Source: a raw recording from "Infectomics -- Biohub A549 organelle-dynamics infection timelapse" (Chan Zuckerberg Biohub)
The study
Live A549 human lung adenocarcinoma cells carrying fluorescent reporters were filmed in 3D on Mantis, a combined label-free and light-sheet microscope, to record organelle dynamics with and without flavivirus infection. With this marker, 9 uninfected fields (well A2) and 45 Zika virus fields (MOI 5, five wells) were filmed.

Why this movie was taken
It is one uninfected control field (no virus or vehicle added), for comparison with the Zika wells. Left: fluorescence, green = SEC61B (endoplasmic reticulum), magenta = pAL17 (viral infection reporter). From general knowledge, not the record, such sensors are anchored in the ER and move into the nucleus once the viral protease cuts them. Right: label-free phase of the same field, one plane. 57 frames, 30 min apart, from 5 h to 33 h after the other wells were infected (taking the archive's time as the first frame); 0.260 µm per pixel. Nine frames are empty and shown black. Fluorescence is a projection that may not span the whole cell depth, reduced in size, with fixed contrast and gamma 0.7; the brightest parts can saturate. Bleaching, drift and focus are uncorrected. Fields of one well may overlap. The field was not chosen for what it shows and may be uneventful.

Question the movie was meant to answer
Without virus, how do the ER marker, the distribution of the infection reporter, and cell shape and number behave over these hours?

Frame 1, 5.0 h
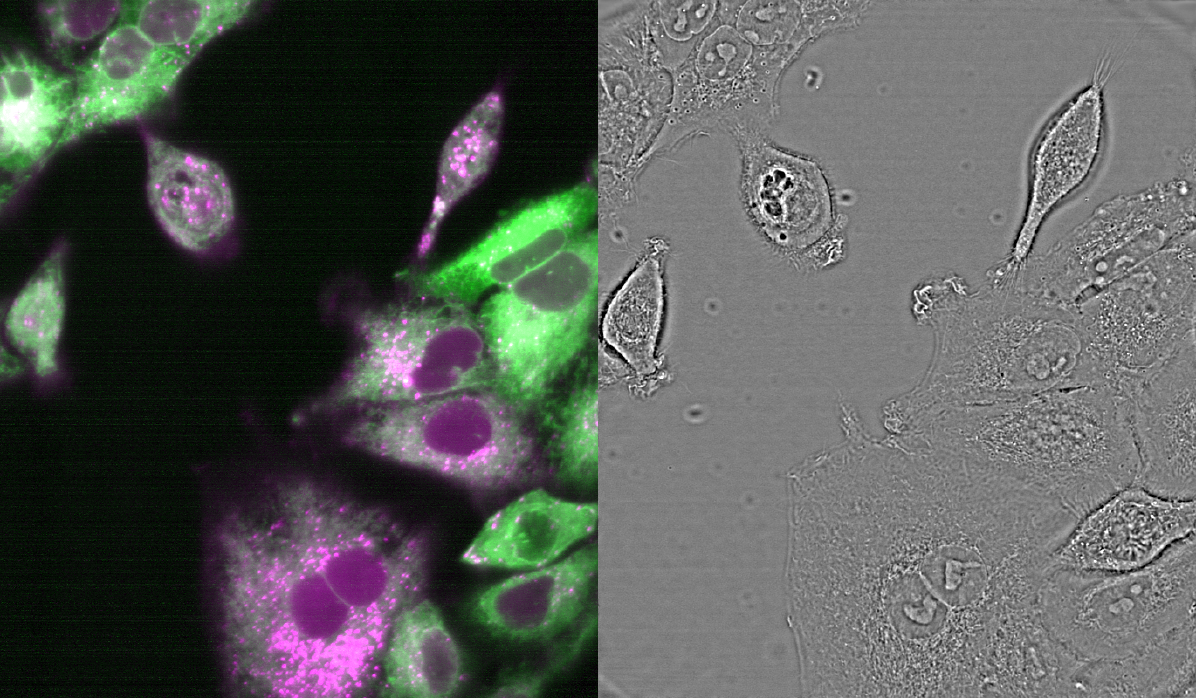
These are A549 lung adenocarcinoma cells, an adherent epithelial line, growing without virus as loose islands around open substrate. SEC61B, a subunit of the ER translocon through which new secretory and membrane proteins enter the ER, marks that organelle as nuclear envelope rims and a cytoplasmic network thinning toward the cell edge. Its level varies several-fold between neighbours, probably because they express different amounts of the transgene.

A comparable sensor co-localises with the ER until flavivirus protease frees a fragment that enters the nucleus (PMC9640912). Zika remodels the ER and supplies that protease, so this well shows what both markers do without it. Here pAL17 is mainly cytoplasmic and ER-like, with faint nuclear rims and bright perinuclear puncta, perhaps lysosomes or other vesicles. A weaker diffuse signal lies inside nuclei, mostly at 0.7 to 0.9 of the surrounding cytoplasm. It looks strong in the two cells at the island's free edge and the very large, apparently binucleate cell because SEC61B is nearly absent there. With no virus added it must be baseline, perhaps untethered protein, leaky release or background, so faint nuclear signal alone cannot indicate infection.

Most cells are flat, with visible nucleoli and ruffled margins, while spindle-shaped cells hold on by thin processes. One compact cell carries large vacuoles. A compact SEC61B-bright cell is probably in mitosis: its ER surrounds a dark centre with no nuclear rim.

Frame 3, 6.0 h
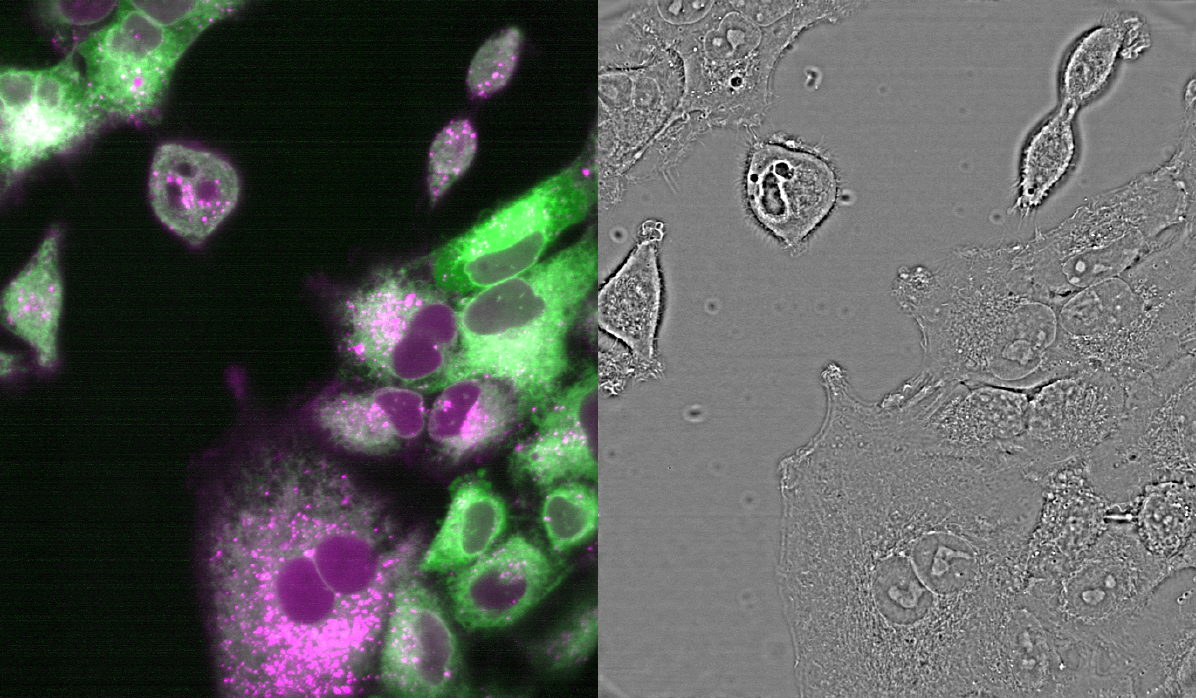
Three cells divide within this hour, so the uninfected population is actively cycling. The spindle-shaped cell in the open gap becomes a rounded pair by 5.5 h, then elongates into two daughters still joined by a thin bridge. The compact, SEC61B-bright cell that already lacked a nuclear rim at 5.0 h also splits, its daughters linked by what is probably a midbody.

The lower free-edge cell is the most informative. At 5.5 h its central pAL17 has fallen to about a third of the former nuclear level and the ER surrounds a dark zone, presumably chromosomes and spindle after nuclear envelope breakdown. By 6.0 h two daughter nuclei have SEC61B rims, and pAL17 is back at about the level of the mother's nucleus. Such rapid refilling suggests a small soluble pool of reporter being re-imported, making fixed background less likely, though it does not explain how that pool arose without virus.

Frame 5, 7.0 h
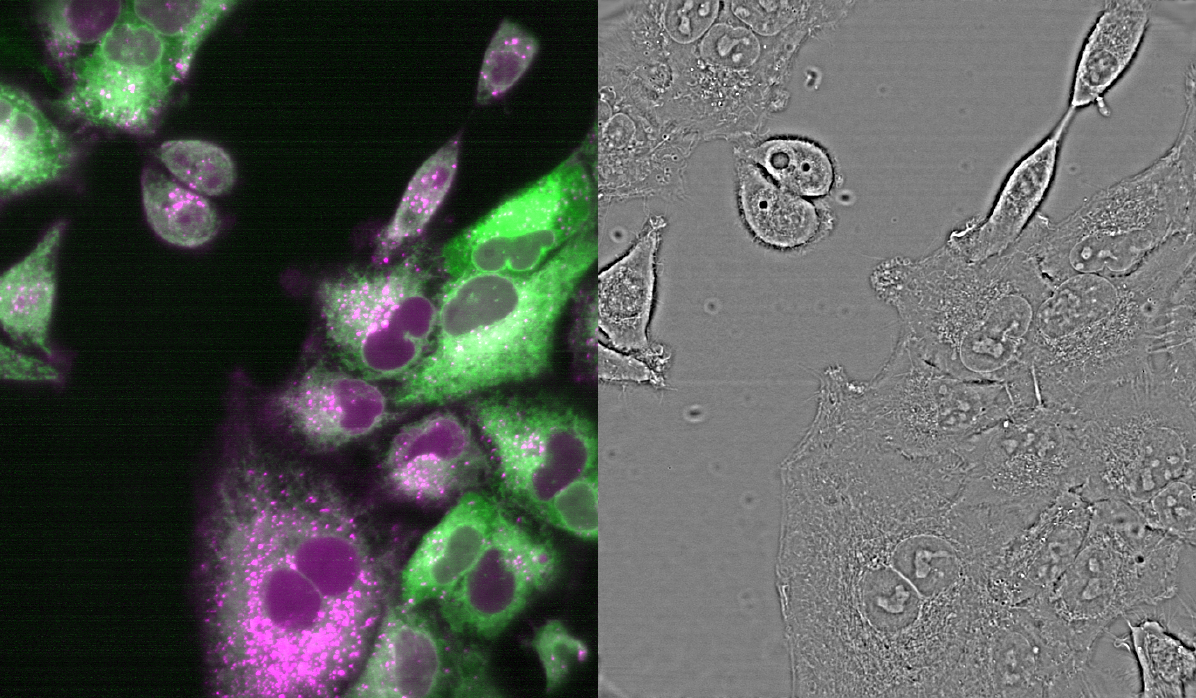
The vacuolated cell divides, so its vacuoles do not block the cell cycle. It retracts into a small sphere by 6.5 h with the vacuoles still inside, and by 7.0 h it has become two daughters pressed together. These show only a few small round inclusions, so the large vacuoles probably shrank, broke up or were shared out, though some may lie outside the phase plane.

Earlier daughters are returning to interphase. The free-edge pair moves apart and spreads, each keeping a pAL17-filled nucleus, while a SEC61B-bright neighbour extends toward the space between them. The SEC61B-bright siblings also flatten. The spindle-shaped sisters crawl apart, still joined by a stretched bridge, and pAL17 is now visible in their nuclei, supporting re-import after division.

Some nuclei also change shape without virus: one SEC61B-bright cell's nucleus becomes deeply notched, with its ER rim following the fold. Cytoskeletal forces are a plausible cause.

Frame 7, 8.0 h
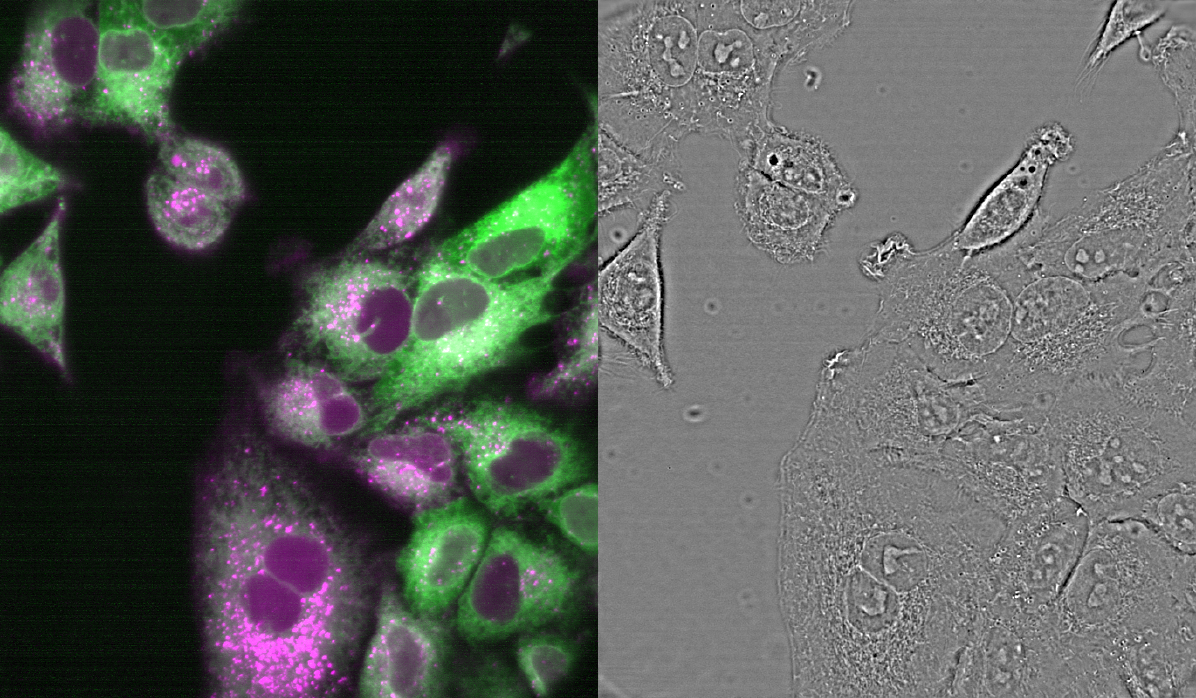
The spindle-shaped sisters finish separating about two hours after dividing. The bridge thins to a taut thread at 7.5 h and is gone by 8.0 h, leaving one sister with a blunt, ruffled front while the other crawls out of view. Either ESCRT-driven abscission or breakage under traction could have cut it. The formerly vacuolated cell's daughters remain side by side but re-spread, losing their rounded profile and putting out ruffled margins, as adhesions probably rebuild after mitosis.

Nuclear folding proves reversible. The deeply notched SEC61B-bright nucleus smooths to an oval, and in the upper free-edge cell an ER-lined cleft spanning the nucleus shortens to a small infolding. Meanwhile the lower free-edge cell's nucleus folds. Clefts in both free-edge cells face the perinuclear pAL17 puncta, so pulling or crowding around the centrosome is a plausible cause. pAL17 still fills these folded nuclei, giving no sign of gross envelope leakage.

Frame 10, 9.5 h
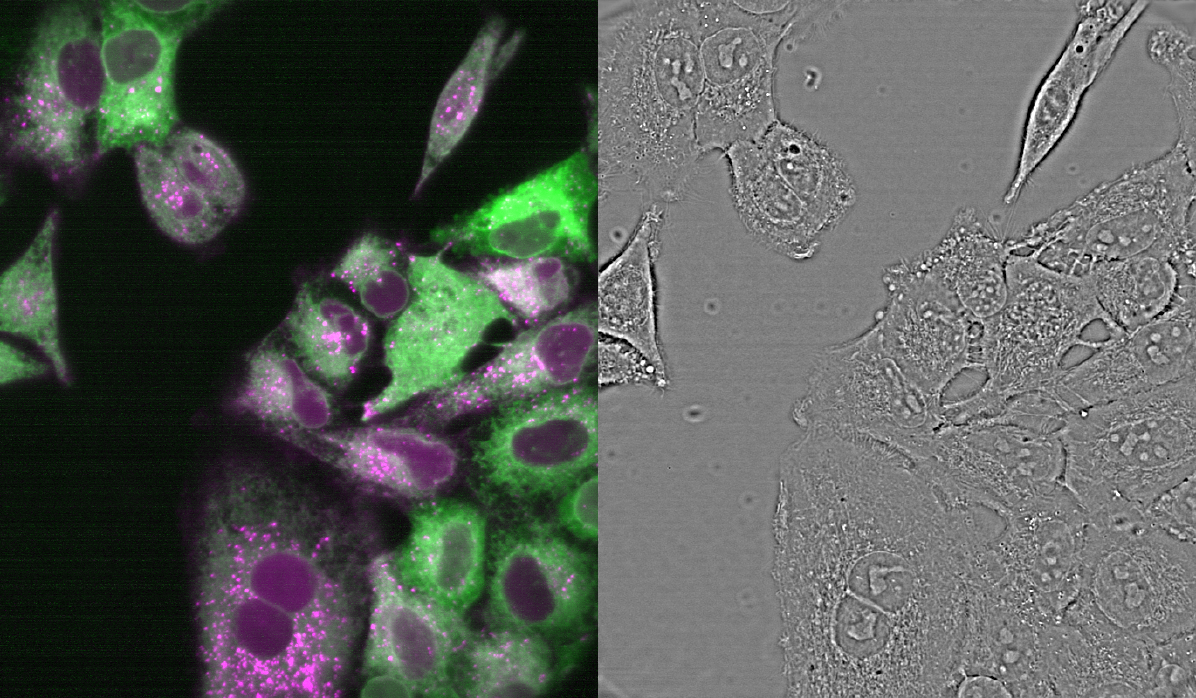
Two more cells along the free edge enter mitosis. By 8.5 h the upper free-edge cell has shrunk to a spindle, leaving a fringe of retraction fibres and opening a gap beside its neighbour. Its pAL17-filled nucleus is gone, as expected once the envelope breaks down and soluble reporter spreads out. By 9.5 h two daughters sit there with SEC61B rims and pAL17 back in their nuclei, a second case of rapid re-import. One daughter nucleus is lobed around bright puncta, probably because it re-formed against the centrosome and its vesicles. The cleft I put down to interphase crowding at 8.0 h may instead have been an early sign of mitotic entry.

The SEC61B-bright neighbour retracts next. Its rounded nucleus at 8.5 h has no rim by 9.5 h and SEC61B spans the cell, suggesting envelope breakdown, although it remains angular and attached.

The remaining spindle-shaped sister pulls free of the island and crawls off, meeting another cell, possibly its sister.

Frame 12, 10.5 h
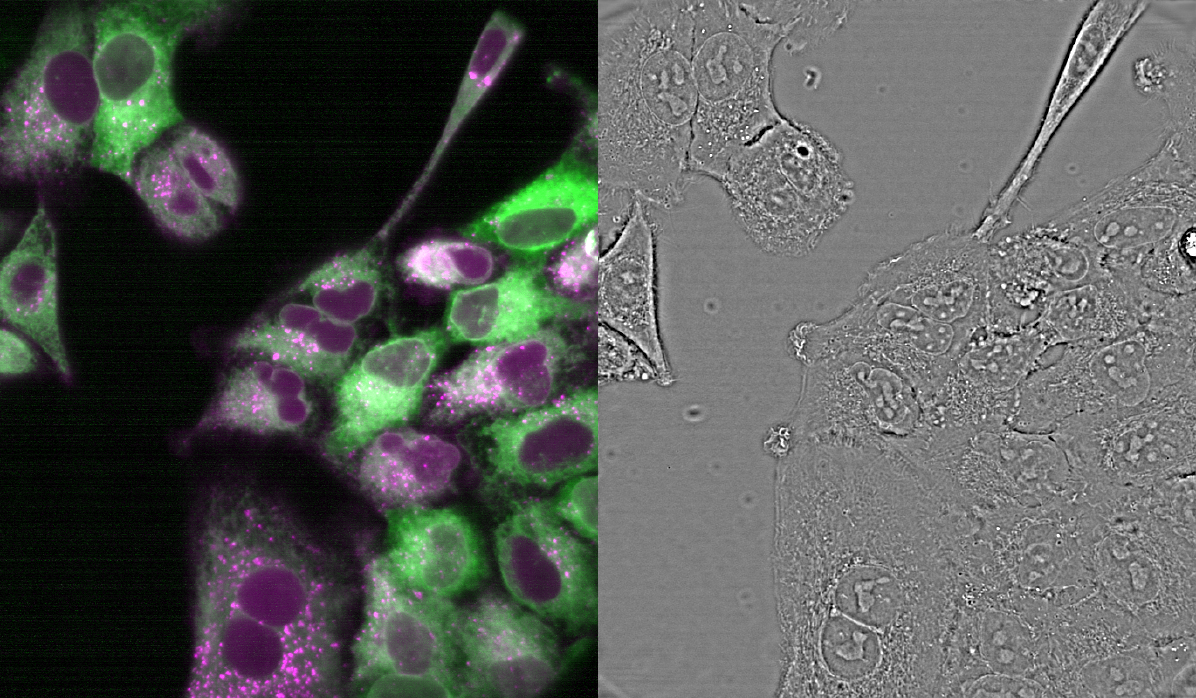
The SEC61B-bright cell completes mitosis, confirming the suspected envelope breakdown. By 10.0 h it has become two compact daughters with small, ER-rimmed nuclei. By 10.5 h these nuclei have enlarged markedly, as expected when import resumes and chromatin decondenses, and the daughters have spread, closing most of the surrounding gaps. Their nuclei contain at least as much pAL17 signal as those of neighbours. They only look poorer in reporter because strong SEC61B signal, probably from ER above and below the nucleus, overlies it, so some of the pAL17 there may also be ER-bound.

Nuclear lobing becomes more pronounced across the free edge. The lower free-edge cell's nucleus is now pinched into several lobes, and one newer daughter keeps a waisted nucleus. The lower cell has stayed folded since 8.0 h without dividing again, weakening my suggestion that clefts herald mitosis. Crowding or cytoskeletal tension remains plausible, and pAL17 is still retained inside.

A spindle-shaped cell stretches a long process back to the island's apex while its nucleus, now clearly pAL17-filled, lies at the far end, so contact with the island is reversible.

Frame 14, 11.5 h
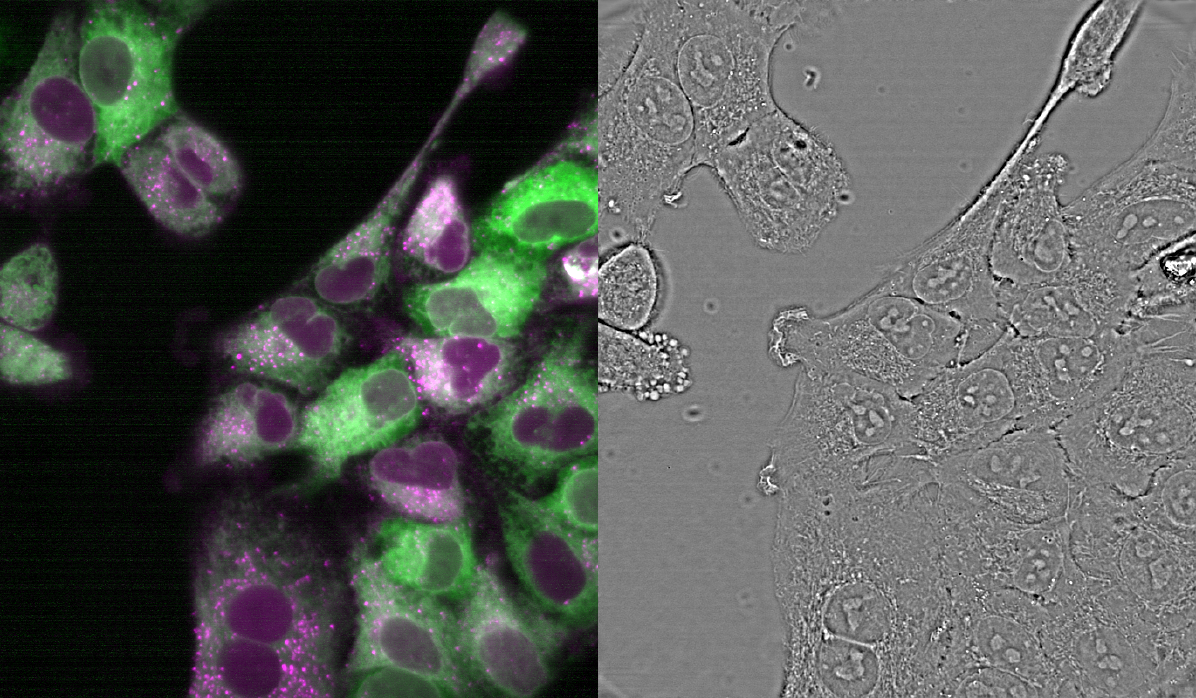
Cells at the island's free edge are polarising to migrate outward. The compact pAL17-bright cell behind the apex turns its ER- and puncta-rich side toward open substrate, and by 11.5 h its front ruffles there while its nucleus trails. The neighbouring apex daughter stretches along the spindle-shaped cell's process, so the two remain in contact while the spindle cell's nucleus moves outward, probably beyond the field.

A small cell outside the island probably enters mitosis. Its nucleus, with reporter inside, is visible at 11.0 h, but by 11.5 h the cell has rounded and its clear nucleus is gone. The blebbing cell beside it is a neighbour rather than a sister, because the two were already separated by a distinct border at 11.0 h.

Nuclear folding can be fast: a SEC61B-rich cell's oval nucleus becomes deeply bilobed between 11.0 and 11.5 h, while one recent daughter loses a small lobe. Several indented nuclei have puncta gathered on their concave side, supporting pulling or crowding around the centrosome, and pAL17 stays inside.

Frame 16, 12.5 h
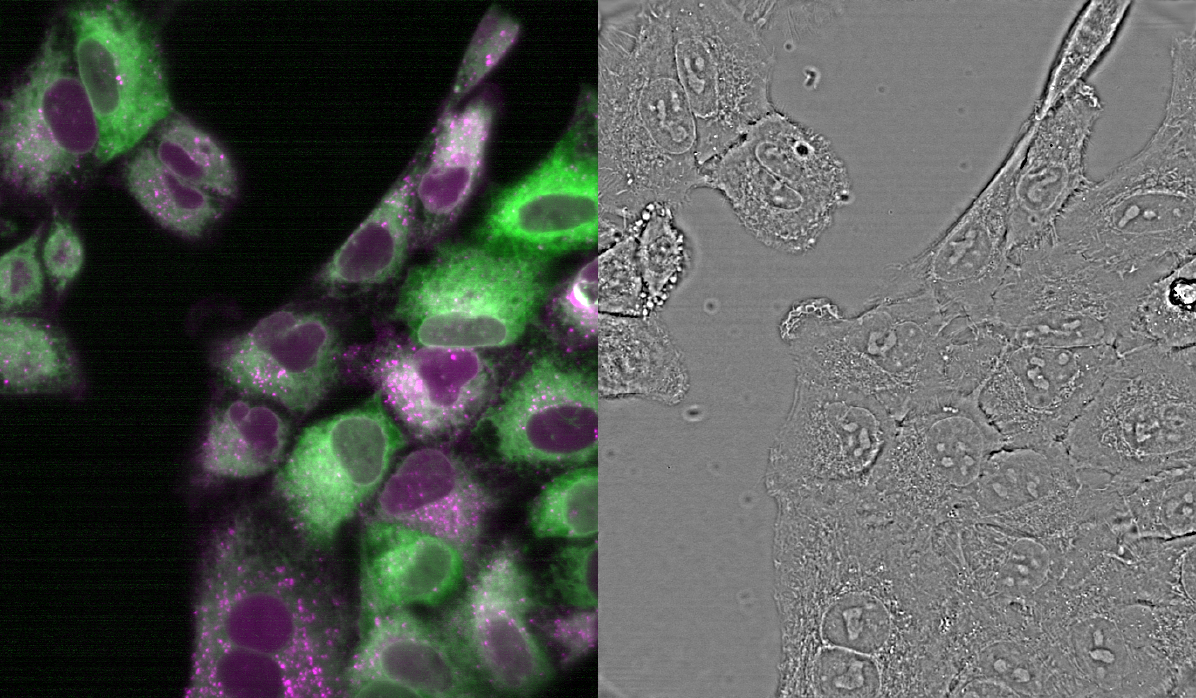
The rounded cell outside the island divides. By 12.0 h it has become two small round bodies, and by 12.5 h each daughter has an ER-enclosed centre, probably a re-forming nucleus, while the surface still blebs. Its neighbour blebs through 12.0 h, then flattens into a smooth-edged cell by 12.5 h. Nothing here reports why it blebbed; shifting contacts or cortical contractility are possible.

The compact pAL17-bright cell keeps migrating outward. Its ER- and puncta-rich front reaches the spindle cell's process by 12.5 h with the nucleus trailing behind, and the apex cell's nucleus elongates along the same axis, as expected if tension or traction aligns them.

Nuclear folds again prove reversible. The SEC61B-rich cell's bilobed nucleus flattens to a shallowly notched bar by 12.0 h and a smooth one by 12.5 h, lying against its neighbour's pAL17-filled nucleus, so crowding probably helps shape it. A bilobed nucleus nearby also rounds out and keeps its pAL17, though fine creases remain.

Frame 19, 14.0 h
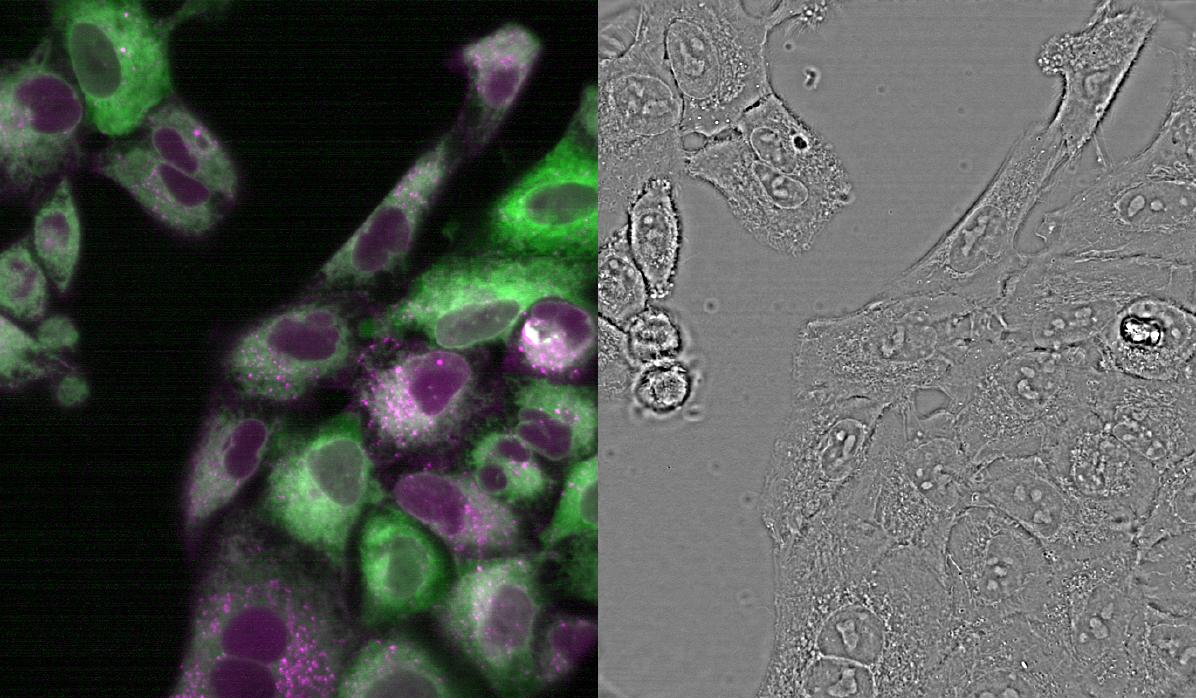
A creased, pAL17-filled nucleus inside the island goes through mitosis, and this gives the clearest sequence yet of reporter release and re-import. At 13.0 h its pAL17 has dropped by more than half while the nuclear space keeps its outline and SEC61B membrane and puncta push in from one side, as expected at envelope breakdown. By 13.5 h two rounded daughters have formed, and by 14.0 h they have spread and pAL17 fills their nuclei again. One daughter has two separate-looking nuclear bodies, either a lobed nucleus or missegregated chromatin.

The compact pAL17-bright cell overtakes the apex cell and now leads outward. It leaves retraction fibres behind, and its front broadens into ruffles while the apex cell stretches along its trail.

Outside the island, the earlier division's daughters keep their nuclei and spread or elongate. The neighbour that had been blebbing now divides too: it shows a reporter-containing nucleus at 13.0 h, rounds up without a clear one at 13.5 h, and is replaced by two SEC61B-containing spheres at 14.0 h. These are almost certainly its daughters, since they occupy the space the rounded cell filled.

